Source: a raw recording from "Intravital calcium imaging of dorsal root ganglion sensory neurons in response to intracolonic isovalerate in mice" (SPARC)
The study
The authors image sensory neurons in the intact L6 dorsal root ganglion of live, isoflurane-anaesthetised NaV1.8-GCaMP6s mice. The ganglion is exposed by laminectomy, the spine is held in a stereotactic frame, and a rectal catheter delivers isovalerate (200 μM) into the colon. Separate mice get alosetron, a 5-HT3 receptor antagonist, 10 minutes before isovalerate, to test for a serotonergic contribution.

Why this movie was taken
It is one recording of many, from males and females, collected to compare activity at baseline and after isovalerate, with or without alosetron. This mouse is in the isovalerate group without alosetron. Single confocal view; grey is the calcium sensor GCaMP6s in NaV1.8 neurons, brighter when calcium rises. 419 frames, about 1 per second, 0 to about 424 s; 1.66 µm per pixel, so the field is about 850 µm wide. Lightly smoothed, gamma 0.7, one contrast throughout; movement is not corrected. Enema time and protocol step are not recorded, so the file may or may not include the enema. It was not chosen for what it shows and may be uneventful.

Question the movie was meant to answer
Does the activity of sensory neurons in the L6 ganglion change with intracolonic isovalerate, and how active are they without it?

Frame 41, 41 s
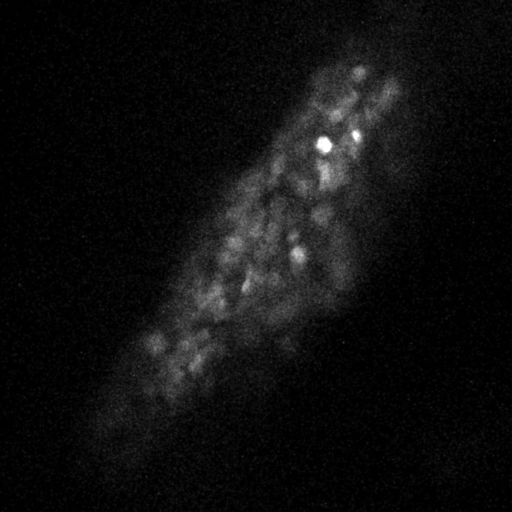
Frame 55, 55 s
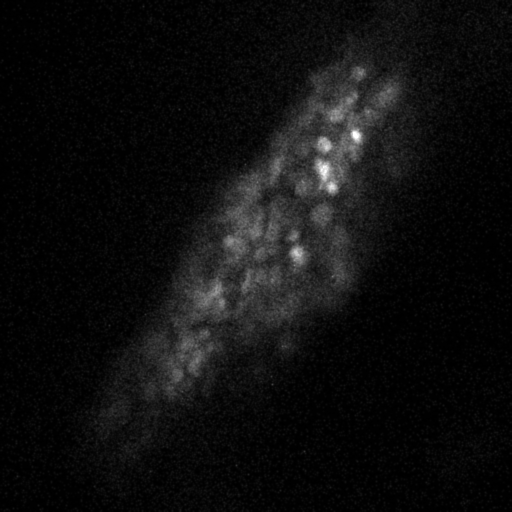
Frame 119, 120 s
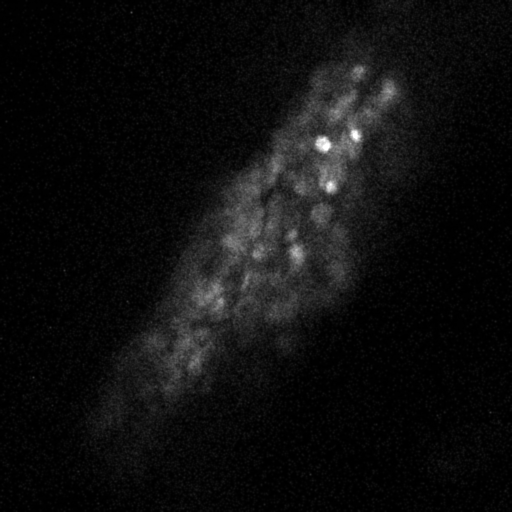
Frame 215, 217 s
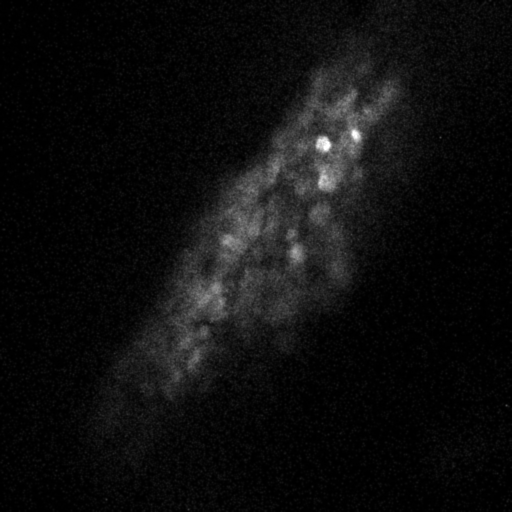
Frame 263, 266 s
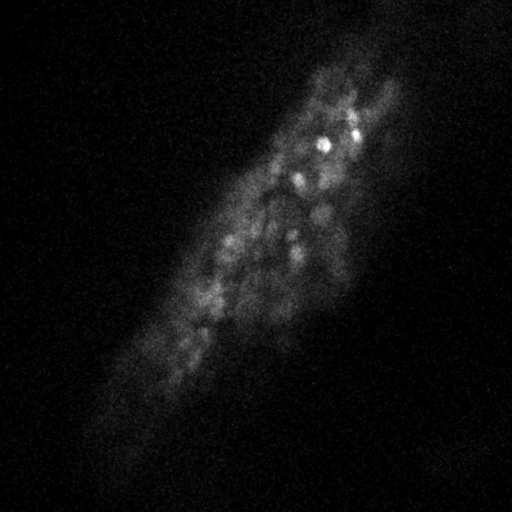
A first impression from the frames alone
One sensory neuron bursts like a slow clock, about every 54 s, for seven minutes. Seen: the kymograph shows abrupt onsets near 39, 106, 152, 205, 259, 313, 371 and 424 s, each rising within about 2 s, holding, then fading to rest. The last five gaps are 53-58 s, while neighbouring somata fire irregularly. Established: uninjured nociceptors are usually quiet or fire irregularly; minute-scale cycles are typical of visceral contractions (bladder, colon) and of vasomotion. Inference: the cell either reads a rhythmic organ or vessel, or has an intrinsic burst generator, perhaps provoked by surgical exposure. Which of these applies is open, and nothing here identifies the cell as colonic.

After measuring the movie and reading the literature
One sensory neuron bursts about every 54 seconds
In one live anaesthetised mouse, a single pain-type sensory neuron switched on eight times in seven minutes, the last six about 54 seconds apart, while other active cells in view were less regular; what sets the beat was not tested.

The cause of this rhythm could not be tested: the file carries no organ pressure, temperature, blood flow, nerve block or enema time. What can be judged is the rhythm itself, and it rests on one neuron.

That neuron, about 25 µm across in the exposed L6 ganglion, turns on eight times in seven minutes. Gaps are 67, 45, 52, 53, 54, 57 and 52 frames, so the steady beat describes the last six onsets better than the whole movie. Each burst rises in two or three frames and lasts roughly 7-15 frames on its unclipped rim.

Could processing have made it? Display clipping hides burst height, but timing and duration survive on the rim and in raw unregistered frames. Frame-to-frame noise is uncorrelated (-0.003), so no temporal averaging is evident, and no frames repeat. Bursts last many frames, so one-per-second sampling does not alias them. The event image is a sharp disc and the bright neighbour stays steady. Locked movement of 0.5 px would have shown; smaller movement might not.

Is it more regular than chance? Among 20 cells with at least six events in six movies, it ranks second (CV 0.13; median 0.44). Allowing for 20 cells, a random process with a minimum gap of up to 20 frames gives p of 0.009 or less; with a minimum of 30 or 35 frames it gives 0.12 or 0.40. So regularity is likely, not proven.

The most regular cell is in another female, JCAN-6-2-141, with gaps of 53, 56, 56, 54, 56 and 48 frames. The same soma also flashes weakly 14 frames before; counting that flash raises CV to 0.32 and the excess regularity disappears. A shared period is therefore a lead. Four other movies have no such cell.

Peripheral organ rhythm and an intrinsic burst generator are equally likely. A late burst followed by an early one hints at an outside clock (permutation p 0.07). That no other measured cell follows hints at the cell itself. Equipment cycling and chance remain real rivals. Vasomotion is less likely: the nearest paper opened, PMC12140901, finds vessel-driven firing in clusters of injured neurons and not in sham or uninjured ganglia.

The record reports baseline activity but no rhythm; the probable parent paper could not be opened. Ten searches found no such single-cell beat, a limited search. New, if it holds, is one evenly bursting neuron without deliberate nerve injury, cause unknown. Longer recordings with bladder and colonic pressure, pad temperature and a distal nerve block would decide.

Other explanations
1. Intrinsic or ectopic burst generator (about 33%). For: a single isolated cell; stereotyped bursts; period unchanged while resting brightness falls. Against: the late-then-early pair; burst length does not lengthen the next gap (r -0.46, n = 7).
2. Equipment cycle such as a thermostatted heating pad (about 12%). For: would give the same period in two mice. Against: not seen in four other movies, no global brightness cycle shown. No log, untestable.
3. Chance regularity in a cell with long refractory bursts (about 12%). For: p 0.12-0.40 after 20 cells if gaps below 30-35 s are impossible; the second mouse fails when its extra flash is counted. Against: p 0.009 or less for refractory periods up to 20 s.
4. Local vasomotion (about 7%). For: PMC12140901 shows vessel movement triggering DRG firing. Against: that is in clusters of injured neurons, never in sham or uninjured ganglia; no locked motion of about 0.5 px, though smaller shifts would be missed.
5. Imaging artefact (about 2%): see full report.

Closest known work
Nearest opened: PMC12140901 (passages). Same: spontaneous GCaMP6s firing of DRG somata in live mice. Differs: nerve injury, multi-cell clusters, vessel-triggered, absent in sham and uninjured ganglia. Left as new: a single, nearly evenly spaced burster in a ganglion without deliberate nerve injury.
PMC11017743 (passages): spontaneous GCaMP6s transients in L4 DRG after inflammation, mostly stopped by nerve lidocaine; no periodic cells in the passages read.
PMC9602904 (passages): bladder afferent bursts with transient contractions; ex vivo nerve, no DRG soma, no 54 s period in the passages read.
PMC5106201 (passages): in vivo DRG GCaMP3, no spontaneous activity after saline.
PMC3791392 (passages): mouse colon afferent endings with muscle paralysed. PMC6513768 and PMC6288476: no match for rhythm words. PMC13588332 (passages): cold responses, no rhythm. PMC4810069 not available.

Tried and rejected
Locking of other cells: none of 12 other active ROIs locked (lowest p 0.11). In a second test of ten ROIs, (y88, x390) gave p 0.018, but only one of seven events (67 units) carries it. Ganglion median p 0.08, with this cell included.
Correction to my first draft: in 6-2-141 two locked ROIs at (y340, x306) and (y346, x321), p 0.04 and 0.03 in a check, lie about 65-80 px away and are not the same cell; the signed test finds no locking there (p 0.84, 0.82). ROIs within about 21 px do vary with the cell, as bleed, surround subtraction or an adjacent cell would give.
Alternating long and short bursts: also on unclipped rim, but chance 0.11. The 33-36 s pair in 7-2-206: not in step. Isovalerate as cause: untestable.

